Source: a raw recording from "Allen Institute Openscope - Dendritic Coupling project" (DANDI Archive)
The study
Awake, head-fixed mice, free to run on a wheel, view Gabor-patch sequences and natural movies that become habitual and are violated in later sessions. Two depths of visual cortex are imaged together to study how coupling between apical dendrites and cell bodies relates to how well visual input matches predictions.

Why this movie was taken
It is one of many recordings, not chosen for what it shows, and may be uneventful. Female mouse 621602 (Rbp4-Cre;Camk2a-tTA;Ai93, 165 days), lateromedial visual area (LM). GCaMP6f in layer 5 pyramidal neurons brightens as calcium rises with activity. Left panel: nominal depth 10 µm, aimed at apical dendrites. Right: 337 µm, aimed at cell bodies. Bright cells may ghost at the same spot in the other panel. Clip 0 to 42.55 s, 160 frames; recorded at 11.2 Hz, 3 raw frames averaged per frame, so brief events are blurred. Motion-corrected and denoised by the authors; contrast fixed but separate for each panel; scale not recorded. Forward movies: 'Touch of Evil' 0.8-9.8, 20.8-29.8 and 40.8-42.6 s; 'worms' 10.8-19.8 and 30.8-39.8 s; 1 s blank between. Recorded running speed 0 cm/s throughout.

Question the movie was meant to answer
How does activity in the dendritic and cell-body planes behave during familiar forward movies, and do the two planes vary together?

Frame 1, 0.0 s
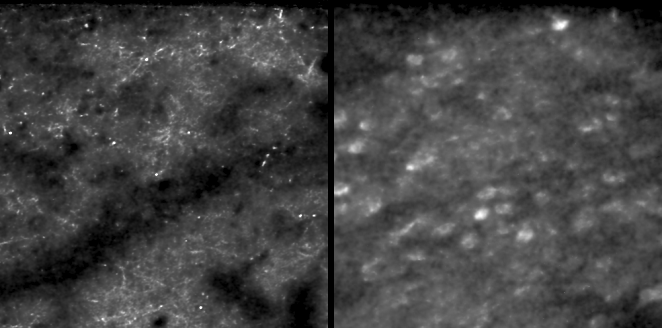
Layer 5 pyramidal neurons in the lateromedial visual area are sampled at two levels of their tree. Their cell bodies lie deep, and their apical dendrites climb to branch into tufts just under the pia. Feedforward visual drive arrives largely on basal and proximal dendrites, while layer 1 tufts collect feedback from higher areas and thalamus. In other work, backpropagating spikes and dendritic calcium spikes link the two compartments, so familiar movies may test whether tuft and soma calcium rise together when input matches expectation.

Just before the first movie, in the blank, the mouse is awake and still. In the superficial plane, GCaMP6f outlines a mesh of thin processes and bright puncta, probably tuft branches with spines or cross-cut dendrites. Dark bands crossing the mesh are probably surface vessels, which carry no indicator and shade tissue beneath. In the deep plane, a few cell bodies stand well above a diffuse neuropil haze, while most are dim; some have darker centres, as expected when GCaMP is excluded from the nucleus. One frame cannot separate high calcium from strong expression, so these bright cells are only candidates for ongoing activity. Nor can it show which tuft belongs to which soma.

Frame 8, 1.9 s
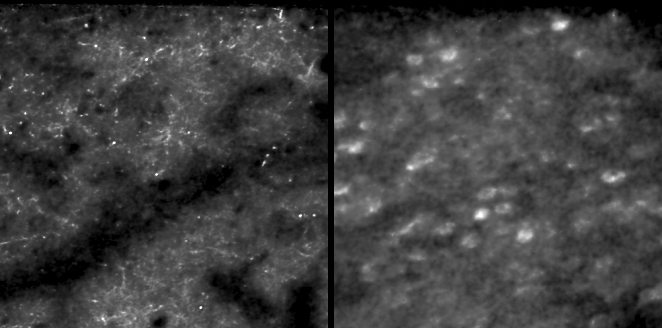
As the familiar "Touch of Evil" clip begins at 0.8 s, the two compartments change on different schedules. In layer 1, a compact node within a cluster of branches radiating from one point is already rising at 0.8 s, peaks at 1.1 s together with a short segment nearby, and is largely back to baseline by 1.6 s, while most of the mesh stays steady. So brief and local a rise suggests calcium entry into part of one neuron's tuft, through a dendritic spike or a backpropagating burst. Its start falls in the frame that begins at movie onset, early for a visual response in this area, so it may have begun spontaneously.

The cell bodies follow more slowly. By 1.6 to 1.9 s a handful of deep neurons brighten, including a ring-shaped soma near the upper left, a smaller neighbour and a cell toward the right edge, while most others barely change. GCaMP6f accumulates over successive spikes, so this probably reflects sparse, visually driven firing. The diffuse haze dims in both planes together, so a shared optical change or bleed between planes is as likely as a fall in background activity.

No soma clearly mirrors the tuft flare, so coupling remains untested; its parent may lie outside the plane. One onset cannot exclude spontaneous activity.

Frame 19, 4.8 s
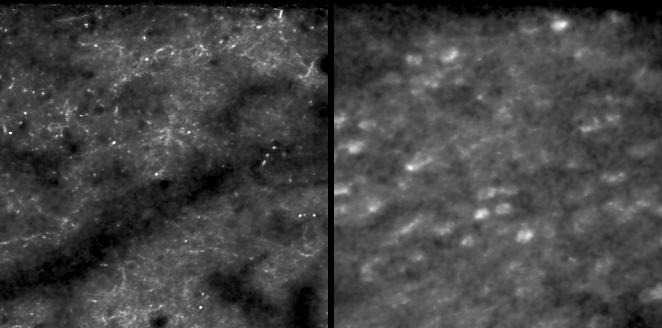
Different layer 5 neurons take short turns being active as the familiar clip plays. The neuron toward the right edge brightens strongly at 2.1 s and again at 2.9 s, its rim standing out around a darker nucleus, and has lost nearly all of that signal by 3.5 s. Two peaks within a second imply repeated firing, and the fall fits firing that stopped near 3 s, followed by buffering and extrusion. A soma toward the lower left flares at 2.7 s and another at the left edge around 2.9 to 3.2 s. The ring-shaped soma of the upper-left group, recruited weakly at onset, then fires harder, with its calcium peaking at 4.0 s and still partly raised at 4.8 s. Staggered timing suggests each cell responds to particular movie content, though a repeat is needed to rule out spontaneous bursts.

The tuft plane shows no comparable event: the mesh stays nearly steady, apart from a pair of puncta brightening near 2.7 s. Somatic firing therefore occurs without an obvious tuft-wide calcium rise here. Backpropagating spikes may have weakened on the way up: in mouse V1, about 40% of somatic calcium events do not reach the distal tuft (PMC6974354). Alternatively, these cells' tufts may lie outside the imaged plane.

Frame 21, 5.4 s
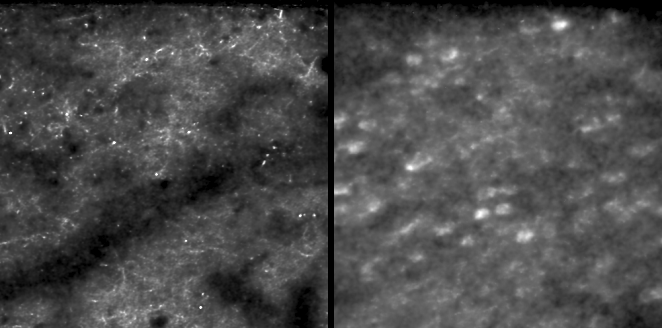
Layer 5 cell bodies stay close to a steady state in this stretch of the familiar clip, while small changes continue in layer 1. The brightest somata hold nearly constant from 4.8 to 5.4 s and no new cell is recruited. Steady brightness fits either stable firing or simply strong indicator expression, so these cells should not be counted as responding here. The ring-shaped soma at the upper left keeps some of the calcium left from its 4.0 s burst.

In the tuft plane, the compact cluster of branches near the middle of the field, just above the large shaded vessel band, holds steady against its surroundings. The diffuse haze rises slightly in both planes together, which makes the cluster look less distinct without any loss of its own calcium. A few puncta in the left part of the field brighten at 5.4 s, the clearest of them by about half over its level at 4.8 s. So small and confined a rise could come from a spine, a bouton or a cross-cut branch. No deep neuron changes in step, so this local layer 1 signal has no visible somatic partner, though the parent cell may not be imaged.

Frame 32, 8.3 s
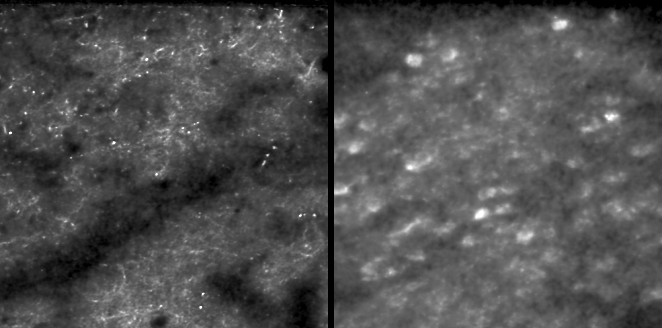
Layer 5 neurons keep taking turns as the clip runs on, and layer 1 now shows a more sustained event. The tapered cell left of centre in the deep plane brightens from about 5.9 s, peaks at 6.4 s, has lost roughly half its rise by 7.0 s and is near baseline by 8.0 s, consistent with a burst of spikes followed by calcium clearance. By 8.3 s the left member of the upper-left pair and a soma toward the right edge are clearly brighter than at 7.8 s, so their calcium rose within about half a second; most other somata hold steady.

In the superficial plane, puncta near mid-field brighten from about 7.0 to 7.8 s and largely fade by 8.3 s. A faint beaded line running out from them across much of the field brightens with them, and so do puncta in the upper-left part of the field. Such matched timing over so wide a span probably reflects calcium in one neuron's process, perhaps a tuft branch with active spines. A beaded layer 5 axon fits at least as well, so not every superficial signal need be dendritic. The signal fades as the two somata rise, which gives no evidence that they are its parent.

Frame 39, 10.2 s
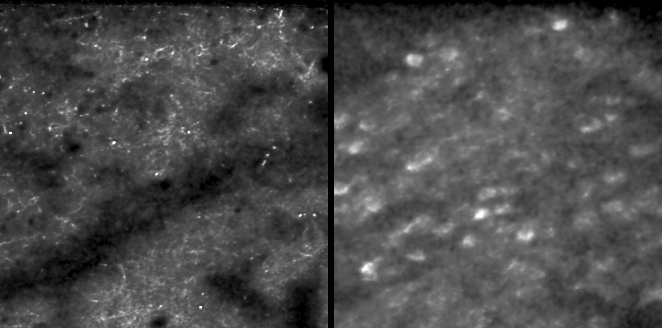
The upper-left neuron fires a strong burst as the familiar clip nears its end. Its calcium climbs to the highest level seen in this cell so far at 8.6 s, falls through 9.1 s, and then holds a plateau about a third of the way up its rise from 9.6 to 10.2 s. A rise within two frames fits an intense volley of spikes. The early fall fits calcium unbinding from GCaMP6f and being pumped out, and the plateau suggests the cell kept firing at a lower rate. The soma toward the right edge peaks at 8.3 s and fades, so the two cells' bursts overlap but peak apart.

A different neuron, at lower left, becomes clearly brighter at 9.9 s and brighter still at 10.2 s, just as the screen goes blank at 9.8 s. It may respond to movie offset, but late clip content or spontaneous firing could do the same.

Layer 1 shows no matching flare; its mid-field puncta mostly keep fading. Even this strong somatic burst has no visible tuft partner, though that cell's tuft may lie outside the plane.

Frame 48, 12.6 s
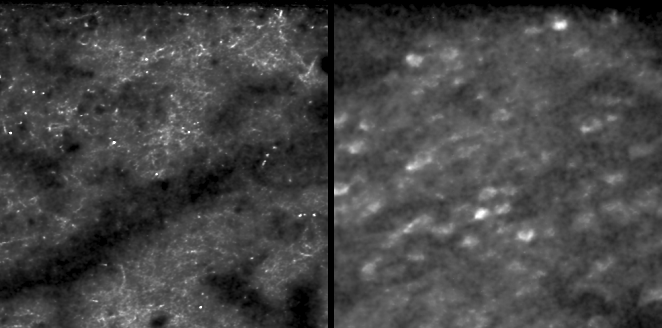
The upper-left neuron fires a second strong burst as the screen changes from blank to the familiar "worms" clip, which starts at 10.8 s. Its calcium has already made more than half its rise in the frame at 10.7 s, which straddles movie onset, then fills the soma from 11.0 to 11.5 s and falls through 12.3 s, still well above its level before either burst. The rise is so early that firing probably began in the blank, which argues against a simple response to "worms". The sustained peak and slow fall suggest several spike volleys. The same cell burst at 8.6 s, late in the previous clip, and never fully settled between.

The lower-left neuron has lost most of its signal by 10.7 s, so its firing probably stopped during the blank. A small cell or thick process left of mid-field flares for about one frame at 12.3 s. Diffuse signal in both planes is higher at 10.7 to 11.2 s and then eases together, which a shared optical fluctuation or bleed between planes could explain as well as background activity. Layer 1 shows no branch-wide flare during the somatic burst, again leaving that cell without a visible tuft counterpart.

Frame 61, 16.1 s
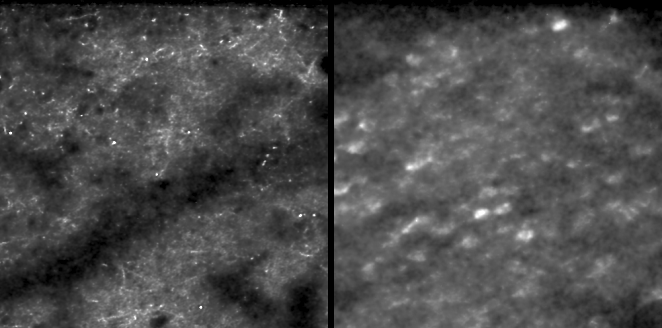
The layer 5 network goes through a quiet stretch of the familiar "worms" clip, with no sustained new burst in either plane. The upper-left neuron, which burst around movie onset, keeps dimming from 12.6 s to about 14.5 s and then stays low. A tail of two to three seconds is long for GCaMP6f after one short volley, so the cell probably kept firing at a falling rate. A neuron at the lower edge of the deep plane brightens for about half a second, at 14.2 to 14.5 s, too briefly to tie to the movie.

By 16.1 s a soma near the left edge and one punctum in the upper part of layer 1 become brighter, the first clear new signals for over a second. They lie far apart, so nothing here joins them. Several other somata show a slightly different profile: a cup-shaped cell now looks filled although its total signal has not risen. Such changes of outline without added calcium could come from a small shift in depth, so I would not count them as linked tuft and soma activity.

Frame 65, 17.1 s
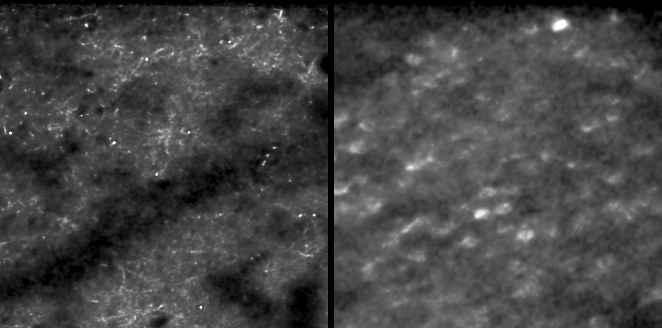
Layer 5 activity shifts between single cells. A soma near the left edge of the deep plane is bright at 16.1 and 16.3 s, then dims by 16.6 s to a faint ring, so its firing probably stopped and calcium cleared around the nucleus. The already bright neuron at the top edge holds steady until 16.9 s and is brighter and fuller at 17.1 s, consistent with a new spike volley, though this rests on one frame. The brightest mid-field somata barely change.

The diffuse haze sinks from about 16.3 s in both planes at once, even where vessels shade the superficial tissue. Less summed activity in dendrites and axons could do this, but so could a shared optical fluctuation or light bleeding between the planes, so it is weak evidence for either.

In layer 1, one punctum near the top peaks at 16.3 s and fades by 16.9 s, and two puncta in the upper-left part of the field brighten at 17.1 s, perhaps spines, boutons or cross-cut branches, while the mesh stays steady. The later pair coincides with the top soma's rise, but two puncta in a single frame cannot establish coupling.

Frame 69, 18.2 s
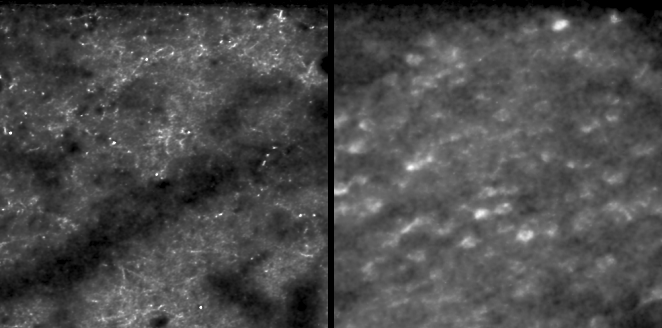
The top-edge neuron finishes its volley as a cluster of layer 1 branches begins to gain calcium. The neuron's signal stays high through 17.4 s, then eases from 17.7 to 18.2 s, leaving the soma bright but less filled. This supports the spike volley suggested at 17.1 s, with firing slowing and calcium being cleared. The upper-left puncta in layer 1 also fade, but one shared rise and fall is still too little to link them.

In layer 1, several branches of the mid-field cluster above the large vessel strengthen slightly from about 17.7 s and are more distinct at 18.2 s. Because they rise above their own surroundings, this is probably weak calcium entry into that part of a tuft, not merely haze.

By 18.2 s, several dim deep somata stand out slightly more, including one at the top-right corner, and the haze has risen in both planes together. Weak recruitment of a few neurons is possible. However, the ring-shaped neuron's dark nucleus is clearer while its rim is no brighter, so a shared optical change or a small depth shift could explain much of the broad brightening. No soma clearly matches the cluster yet.

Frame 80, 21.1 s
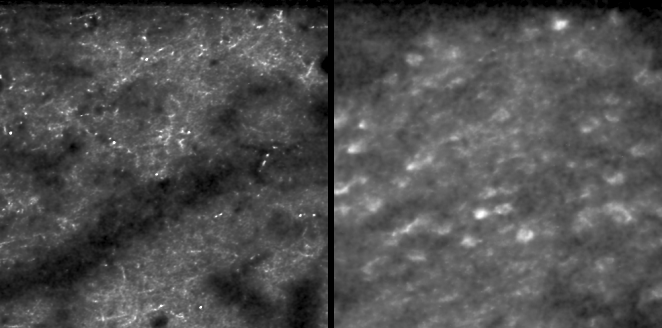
Layer 1 produces its clearest local event so far just after "worms" ends. Branches of the cluster above the large vessel hold a modest rise from 18.2 to 19.3 s, still within the clip. They then flare strongly at 20.1 and 20.3 s, about 0.3 s into the blank, with a short segment to their lower left peaking a frame later. Roughly half the signal is gone by 20.6 s, and a small rise remains at 21.1 s. The parts rise together, which fits calcium entry into one tuft from a dendritic spike or a backpropagating burst, either spontaneous or evoked by movie offset. The node that flared in the same cluster at 1.1 s stays quiet, so intermingled branches of different neurons probably make up the cluster. A single punctum to its left flares separately at 18.5 s.

No deep soma surges with the flare. The arc-shaped neuron on the right is the nearest match: it brightens at 18.7 s with a neighbouring soma, eases by 19.3 s, rises weakly at 20.3 s and again at 21.1 s, just after "Touch of Evil" returns. It is raised over the same seconds as the cluster, but its peaks do not line up with the main flare. A top-right soma also bursts at 18.5 s.

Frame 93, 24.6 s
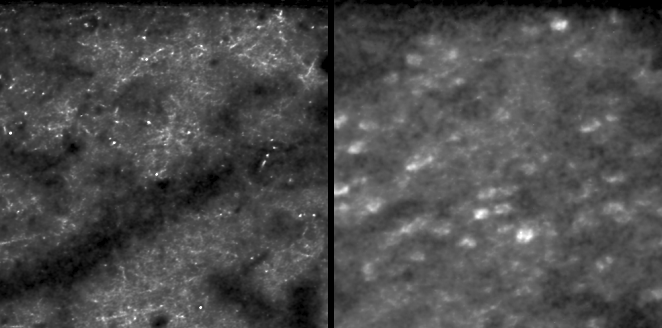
One layer 5 neuron on the right side of the deep plane fires a brief volley early in the second "Touch of Evil" showing. Its calcium starts rising at 21.4 s, fills the soma at 21.7 s, about 0.9 s after onset, and is back near its earlier level by 22.2 s. Its outline overlaps the right-side cell that was active 1.1 to 2.4 s into the first showing, so this is probably the same neuron responding again, more briefly. The arc-shaped neuron peaks at 21.4 s and fades by 24.1 s; it made no such rise at the first onset. A smaller cell or thick process left of mid-field flares at 22.2 s and is dim by 22.7 s, so activity again passes between individual cells.

The bright soma below and right of centre then brightens abruptly at 24.4 s and stays high at 24.6 s, consistent with a new spike volley.

Layer 1 shows no branch-wide flare with any of these events; the cluster above the vessel slowly dims, and two puncta to its left brighten at 24.4 s. The haze also sinks after about 22 s in both planes together, so it does not specifically report deep activity.

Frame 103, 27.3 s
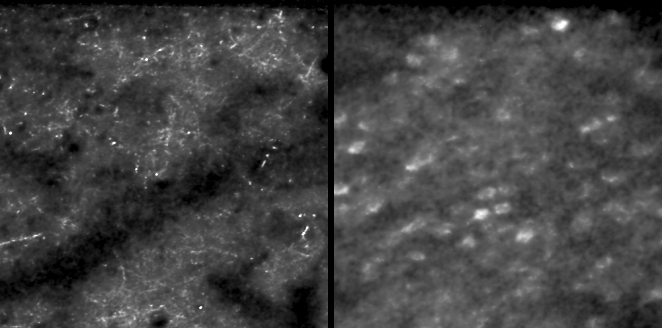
Layer 5 activity passes briefly between deep neurons, and a few layer 1 processes light up within a frame of the last of them. The bright soma below and right of centre loses the calcium of its 24.4 s volley by 25.2 s and stays lower. A soma at the left edge brightens from 26.5 s and peaks at 26.8 s, and the uppermost cell of the upper-left group flares at 26.8 s and peaks at 27.0 s; both are much dimmer by 27.3 s, consistent with short spike volleys.

In layer 1, a straight, beaded process at the left edge lights up at 27.0 s along its whole visible length and is still bright at 27.3 s. A short segment at lower right begins at 27.0 s too and peaks at 27.3 s. Their abrupt rise suggests calcium entry into individual branches or axons, and no bright soma lies beneath either to ghost into this plane. They are far apart and peak a frame apart, so they may belong to different neurons.

The uppermost soma starts about one frame before the two processes and overlaps them, the order expected if spikes led the layer 1 signal. Nothing yet shows that they share a cell, and the left-edge soma is an equally good match in time. Both planes also darken slightly, which cannot produce such local brightening.

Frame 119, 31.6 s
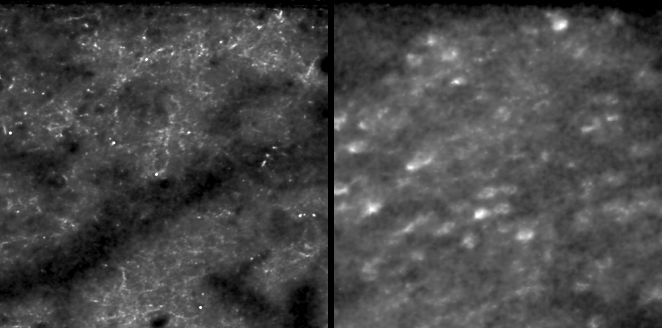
A small set of layer 5 neurons becomes active together shortly after "worms" returns. Before that the deep plane is mostly quiet from 28.1 s, with one exception: a top-right soma bursts at 29.7 to 30.0 s, as "Touch of Evil" ends at 29.8 s, and fades by 30.5 s. It may respond to movie offset, but its first bright frame straddles the offset and the same corner cell has also fired within clips, so a spontaneous burst is as likely. Most other somata hold nearly steady.

A small cell below the upper-left group and a soma toward the lower left brighten from about 31.3 s and are clearly raised at 31.6 s, 0.8 s into the new clip, while the uppermost cell of the upper-left group climbs more slowly from about 31.0 s. This fits a sparse onset response. The upper-left neuron that burst around the first "worms" onset stays quiet, so a different set of cells is recruited this time, and one repeat cannot exclude coincidence.

The layer 1 processes seen at 27.3 s have largely faded by 28.1 s, as expected for brief calcium entry followed by clearance. The tuft mesh shows no flare as the somata brighten, so somatic recruitment again lacks a visible tuft counterpart.

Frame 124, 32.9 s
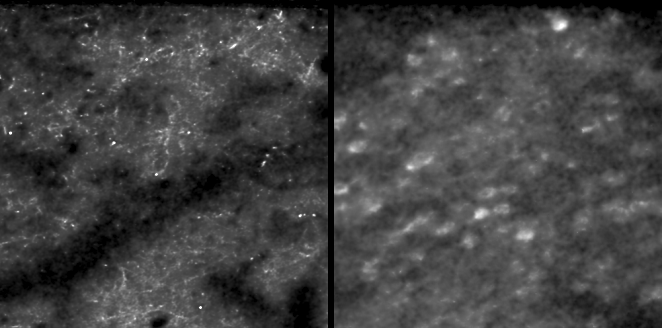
Layer 1 produces a clear, nearly simultaneous flare in separate places as the "worms" onset response passes between deep neurons. The small cell below the upper-left group and the lower-left soma lose most of their extra calcium by 32.1 s, consistent with brief volleys. Meanwhile the uppermost cell of that group, which had been climbing since onset, jumps at 31.8 s, peaks near 32.1 s and is faint by 32.6 s.

At 32.1 and 32.4 s, a short process below the large vessel, a branched cluster on its other side and a smaller spot beyond it light up together, then fade steeply by 32.6 s. Their matched timing suggests branches of one tuft, driven by a dendritic spike or backpropagating burst, though two neurons could share input. A short segment at upper right peaks later, near 32.6 s, so it probably belongs elsewhere. In the deep plane, a beaded process at the right edge also lights up at 32.4 to 32.6 s, probably a dendrite or axon of another active cell.

The uppermost cell's jump leads the layer 1 flare by about a frame. The same soma also led the processes that lit at 27.0 s, but those were different branches, and several other cells were active here, so coupling remains suggestive and unproven.

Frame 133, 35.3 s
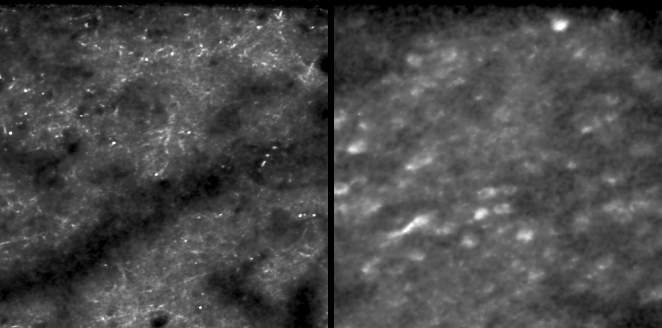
One layer 5 neuron, an elongated cell at lower left in the deep plane, builds up calcium over about two seconds of "worms" while its bright neighbours hold steady. It strengthens from 33.7 to 34.5 s, eases at 34.8 s and is strong again by 35.3 s, consistent with repeated spike volleys. Its tapering process brightens too, so calcium probably rises in both the soma and an obliquely cut dendrite. The first "worms" showing had no sustained burst at the matching time (about 13.7 to 15.3 s), which argues against a fixed response to this content.

A soma at the upper right flares at 34.8 s, together with a small cluster of layer 1 puncta near the top. Both have faded by 35.3 s. They lie too far apart to be ghosts of each other, but one shared flash could be coincidence. No branch-wide tuft signal follows the elongated cell's slower rise.

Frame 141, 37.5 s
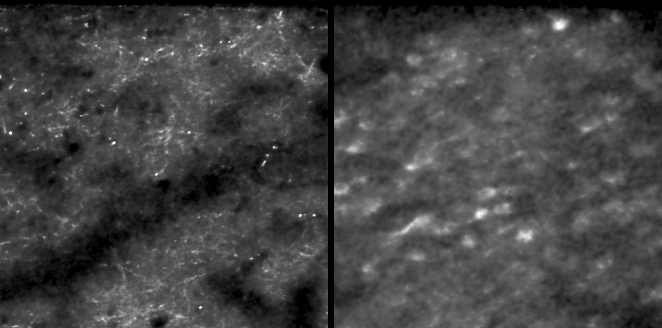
The elongated neuron fires its strongest volley so far, and a second layer 5 neuron then fires briefly. Calcium in the elongated cell peaks at 35.6 to 35.9 s in both soma and tapering process and drops clearly from 36.1 s. The process is near its resting level by 37 s, but the soma settles at about half its peak rise and stays there to 37.5 s. That is too long for simple clearance by GCaMP6f standards, so the cell probably keeps firing weakly, with spikes that no longer raise much calcium in the process.

As it falls, a ring-shaped neuron to its right fills with signal at 36.1 s, then returns to a rim around a darker nucleus by 36.7 s, as expected for a short burst. The same neuron showed no rise at 16.1 s, the matching moment of the first "worms" showing, so this burst is not locked to that content.

Layer 1 shows no branch-wide flare during either somatic event; one left-side punctum brightens at 35.3 s and more strongly at 37.2 s. These bursts therefore add no evidence for tuft-soma coupling, though both tufts may lie outside the plane.

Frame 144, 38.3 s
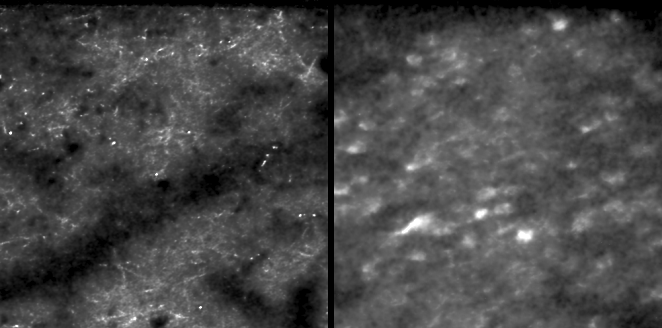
The elongated layer 5 neuron at lower left fires another strong volley. Its somatic calcium is still about half raised at 37.7 s, jumps by 38.0 s to nearly its earlier peak and stays high at 38.3 s. The tapering process brightens with it, but much less than at 35.6 s. A rise this fast fits a burst of spikes, and the weaker process signal suggests that this burst invades the nearby dendrite less fully. Volleys separated by about two seconds suggest intermittent drive or bursting on top of weaker ongoing firing, not one continuous response to the movie.

The bright soma below and right of centre then strengthens and fills at 38.3 s, about a frame later. That may be a new volley, although it rests on one frame. The neighbouring somata change little, so a general brightening or depth shift is unlikely to explain either rise.

Layer 1 shows no branch-wide flare. The cluster above the large vessel holds steady, so this somatic firing again lacks a visible tuft counterpart.

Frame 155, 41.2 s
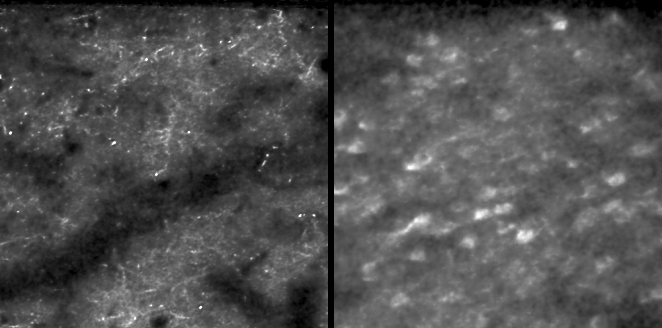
The layer 5 network hands off from late "worms" activity to a few cells active around movie offset. The elongated neuron and the bright soma below and right of centre ease after 38.5 s, but neither returns to rest: both stay well above their earlier levels through 41.2 s, which suggests continued weaker firing. A top-right soma and a small tapered process on the right flare together at 39.3 s and fade by 39.6 s. In the blank, a right-side soma brightens from 39.9 s and peaks at 40.1 s, together with the uppermost cell of the upper-left group and a process beside the bright soma. The two smaller signals fade by 40.7 s; the right-side soma declines more slowly, probably because it fired more.

Layer 1 shows no branch-wide flare at this movie offset, in contrast to the strong flare after the first "worms" ending, so that event was not a fixed offset response. The uppermost soma also fires here without the layer 1 signals that accompanied it at 27.0 and 32.1 s.

At 41.2 s, after "Touch of Evil" returns, a few somata stand out slightly more, while the haze rises in both planes together. A shared optical change could explain the haze; it does not establish coupling.

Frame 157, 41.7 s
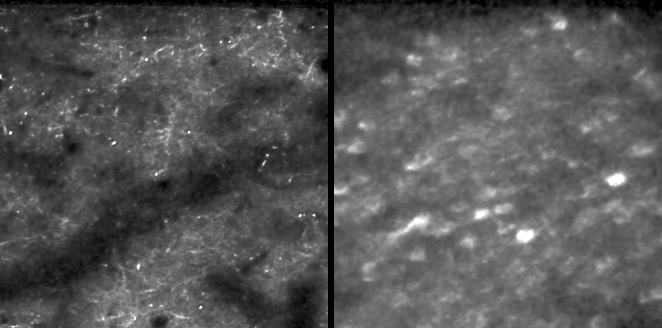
Two layer 5 neurons fire strongly together early in the third "Touch of Evil" showing. The right-side soma surges at 41.5 s, about 0.7 s after onset, and peaks at 41.7 s. The bright soma below and right of centre starts rising in the same frame and is filled at 41.7 s, and the elongated neuron adds a smaller rise. These somata gain far more than their surroundings, so a depth shift is unlikely. The haze also climbs steeply in both planes, which may be shared background or an optical change.

The right-side soma occupies the same place as the cell that peaked 0.9 s into the second showing and from 1.3 s into the first, so one neuron probably responds early in each "Touch of Evil". It stayed quiet after both "worms" onsets. Three showings with different delays are still few, and it was also active in the preceding blank.

In layer 1, a single punctum below the large vessel rises at 41.5 s and peaks at 41.7 s, perhaps a spine, bouton or cross-cut branch. Without a branch-wide flare, these somatic bursts again lack a clear tuft counterpart.

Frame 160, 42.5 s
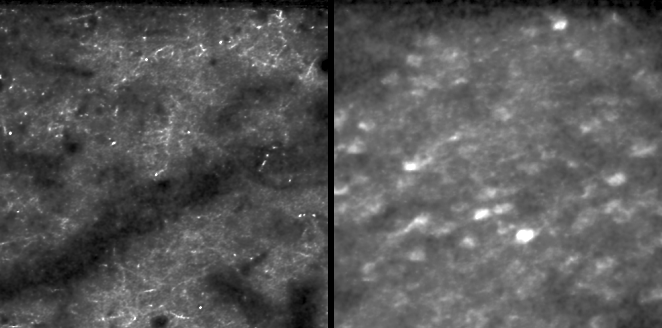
The early "Touch of Evil" response passes to another layer 5 neuron as the recording ends. The right-side soma still holds about two thirds of its surge at 42.0 s and has lost most of it by 42.5 s, which fits a volley followed by calcium clearance. The elongated neuron at lower left also eases after 41.7 s. The bright soma below and right of centre stays filled, consistent with continued firing. A small soma near the left edge brightens briefly at 42.0 s.

At 42.5 s, the tapered cell left of centre flares abruptly and a bright stretch strengthens along its oblique process, perhaps spikes invading a dendrite. A cell there also fired at 6.4 s, much later in the first showing, so this timing is not a clear repeat.

Layer 1 shows no flare, and the punctum below the vessel has lost most of its signal by 42.0 s. Across the clip, most visible somatic and tuft events occurred separately; only the diffuse haze clearly rose and fell together in the two planes, and light shared between them could produce that. Unmatched tufts and somata mean this cannot rule out coupling within individual neurons.

